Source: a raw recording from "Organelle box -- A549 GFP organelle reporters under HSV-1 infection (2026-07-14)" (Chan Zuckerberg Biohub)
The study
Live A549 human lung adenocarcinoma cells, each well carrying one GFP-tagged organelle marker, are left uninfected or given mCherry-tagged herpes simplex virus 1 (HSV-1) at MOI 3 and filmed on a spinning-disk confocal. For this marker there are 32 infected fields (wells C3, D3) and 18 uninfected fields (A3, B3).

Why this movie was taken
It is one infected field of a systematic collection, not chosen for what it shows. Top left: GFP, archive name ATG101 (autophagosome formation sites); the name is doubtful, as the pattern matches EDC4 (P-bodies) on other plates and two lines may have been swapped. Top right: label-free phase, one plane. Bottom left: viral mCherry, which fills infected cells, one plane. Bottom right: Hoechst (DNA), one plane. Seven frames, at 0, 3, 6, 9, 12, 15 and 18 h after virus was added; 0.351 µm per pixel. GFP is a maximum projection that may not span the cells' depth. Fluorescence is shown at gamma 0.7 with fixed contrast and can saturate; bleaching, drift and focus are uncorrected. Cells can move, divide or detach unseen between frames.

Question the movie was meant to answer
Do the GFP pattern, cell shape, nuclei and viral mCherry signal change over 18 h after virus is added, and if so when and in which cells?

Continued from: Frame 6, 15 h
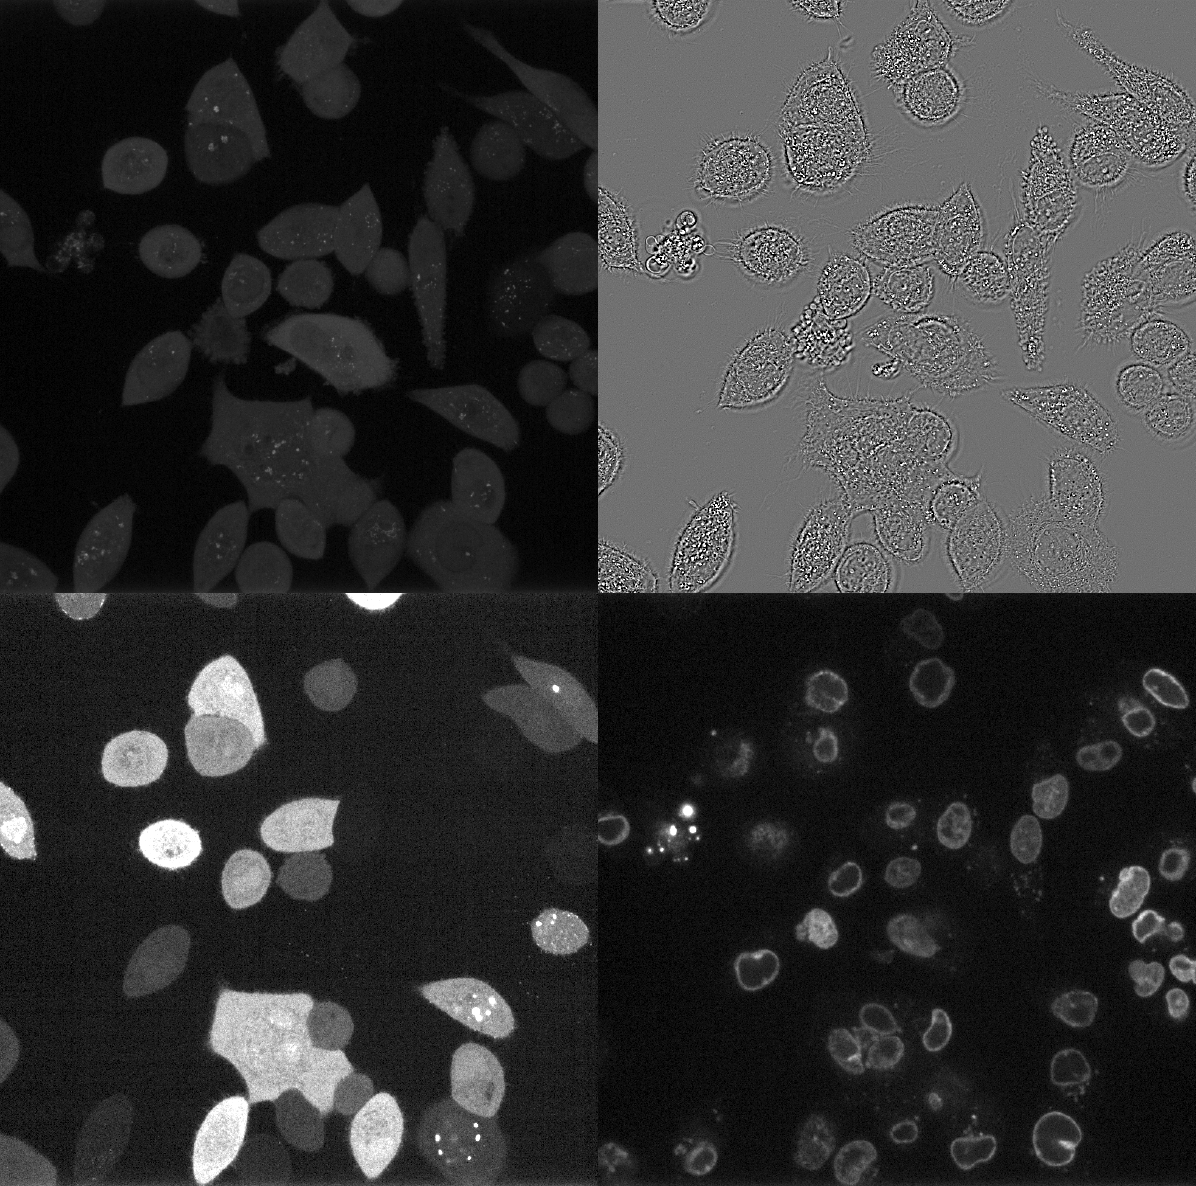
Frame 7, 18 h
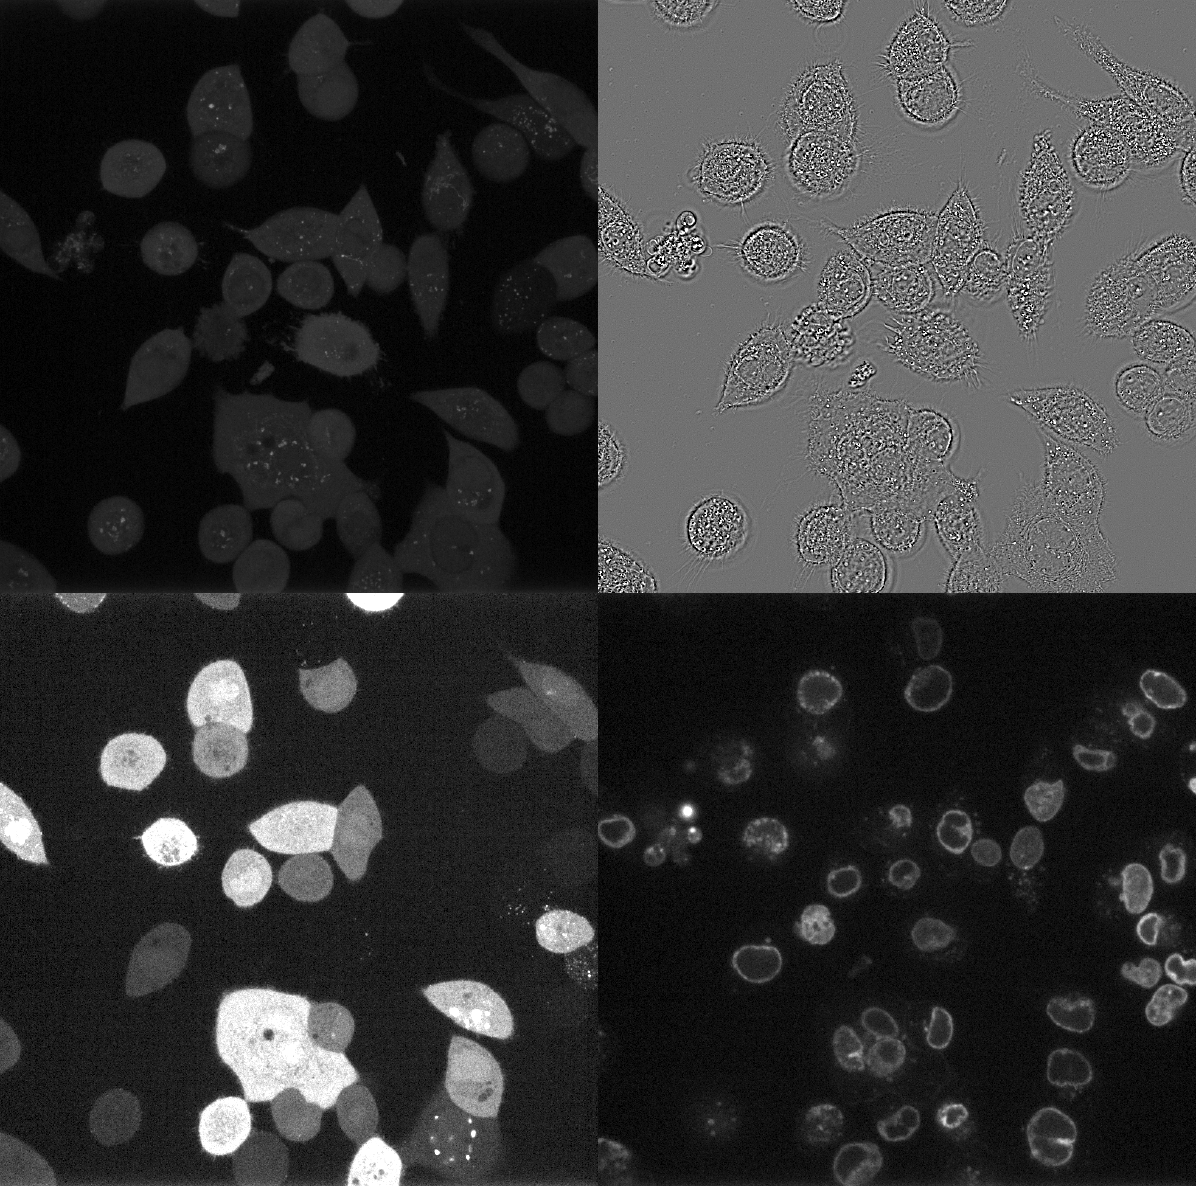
Infection is still advancing in late cells. The narrow cell abutting the bright central cell goes from barely detectable mCherry to clear expression in 3 h, while its chromatin, already mottled with dark gaps, opens into a rim, again pairing reporter rise with replication-compartment growth. The two cells keep different mCherry levels across a sharp border, so fusion does not explain it; spread from its neighbour or delayed expression could.

Adhesion keeps failing: the bright and dim lower-left spindles both round up, so rounding does not track reporter level. Both cells of the upper infected pair are now compact, and the central mCherry-negative cell also retracts despite its textured nucleus. Uninfected cells have spread nearly to confluence by now and have divided, so general culture stress does not explain this; undetected infection or signals from infected neighbours could.

The fused cell brightens and a vacuole-like space excludes both mCherry and GFP. Its GFP puncta are no more numerous but brighter. Puncta multiply in the dim upper-right infected cell, remain sparse in many others, and form threads in the narrow cell and in a mCherry-negative cell. Diffuse GFP is about 40% below its 0 h level, in negative as well as positive cells, but does not fall comparably in uninfected wells, so bleaching alone is not the cause. Fine mCherry specks over negative cells beside infected ones may be released virus or debris.

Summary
HSV-1 turns the host nucleus into a site for viral gene expression and genome replication, and here infected A549 cells pass through this asynchronously. At 0 h they are mostly spread, with textured nuclei, scattered GFP puncta and no mCherry. By 3 h many narrow before the reporter is detectable, whereas uninfected cells keep spreading. At 6 h about six cells show faint mCherry and several nuclei hollow, two of them without detectable mCherry. By 9 h about a dozen are clearly positive, and in many the DNA is a thin rim, as expected if replication compartments push host chromatin outward. One lower cell, with a single even mCherry level and at least three nuclei, one hollow and others still textured, has probably formed by fusion. From 12 to 18 h expression intensifies and new cells become positive; in two cases faint mCherry appears first and the nucleus opens into a rim over the next 3 h, so the order varies between cells. Whether late cells were infected later or expressed later is unresolved. Some cells round, respread and round again. A few cells remain mCherry-negative at 18 h.

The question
The movie and its controls answer most of this. Viral expression is clear: faint at 6 h, widespread by 9 h, and brighter and in more cells through 18 h. Nuclear hollowing begins around 6 h, is pronounced from 9 h, is largely confined to cells that are or become mCherry-positive, and is absent from the uninfected field examined late. Cell shape changes by 3 h: cells cover about 60% of the field at 0 h and 32% at 18 h, while uninfected cells spread toward confluence and divide. Negative cells retract too, so the change belongs to the infected wells but not only to reporter-positive cells. GFP puncta halve by 3 h, but uninfected wells show the same loss, so that is not viral. Later, puncta become larger and brighter relative to diffuse GFP in infected fields while they stay small in uninfected ones. Diffuse GFP falls about 40% here, in positive and negative cells alike, without a comparable fall in uninfected wells. Host shutoff, known for HSV-1 (PMC7925104), could explain this, but nothing here reports it. The marker's identity remains open.

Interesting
1. Reporter level and nuclear remodelling separate. The dim left-centre spindle-shaped cell has a hollow nucleus by 9 h, beginning at 6 h without visible mCherry, yet stays dim to 18 h as that nucleus grows. Replication may proceed with weak late expression, or reporter output may be limited. The mismatch is clear, its cause is not. Staining for ICP8, newly made viral DNA and late proteins would test this.

2. In the large lower-right cell, mCherry foci persist from 9 h, and most lie within about 3 µm of the nuclear rim throughout, while diffuse signal stays low. They could be assembly or egress sites, or protein aggregates; confidence is moderate for location, low for function. Z-stacks with lamin and capsid staining, then electron microscopy, could decide.

3. GFP forms branching threads in several cells from 9 h, some around the time mCherry appears and some in negative cells. Threads also occur in an infected field of another well but were not found in three uninfected fields. In the fused cell, puncta instead stay equally numerous and brighten near the nuclei. The shapes are fairly certain; their nature is not, and threads are unlike the usual round P-body. Co-imaging with LC3, DCP1A, mitochondria and ER would help.

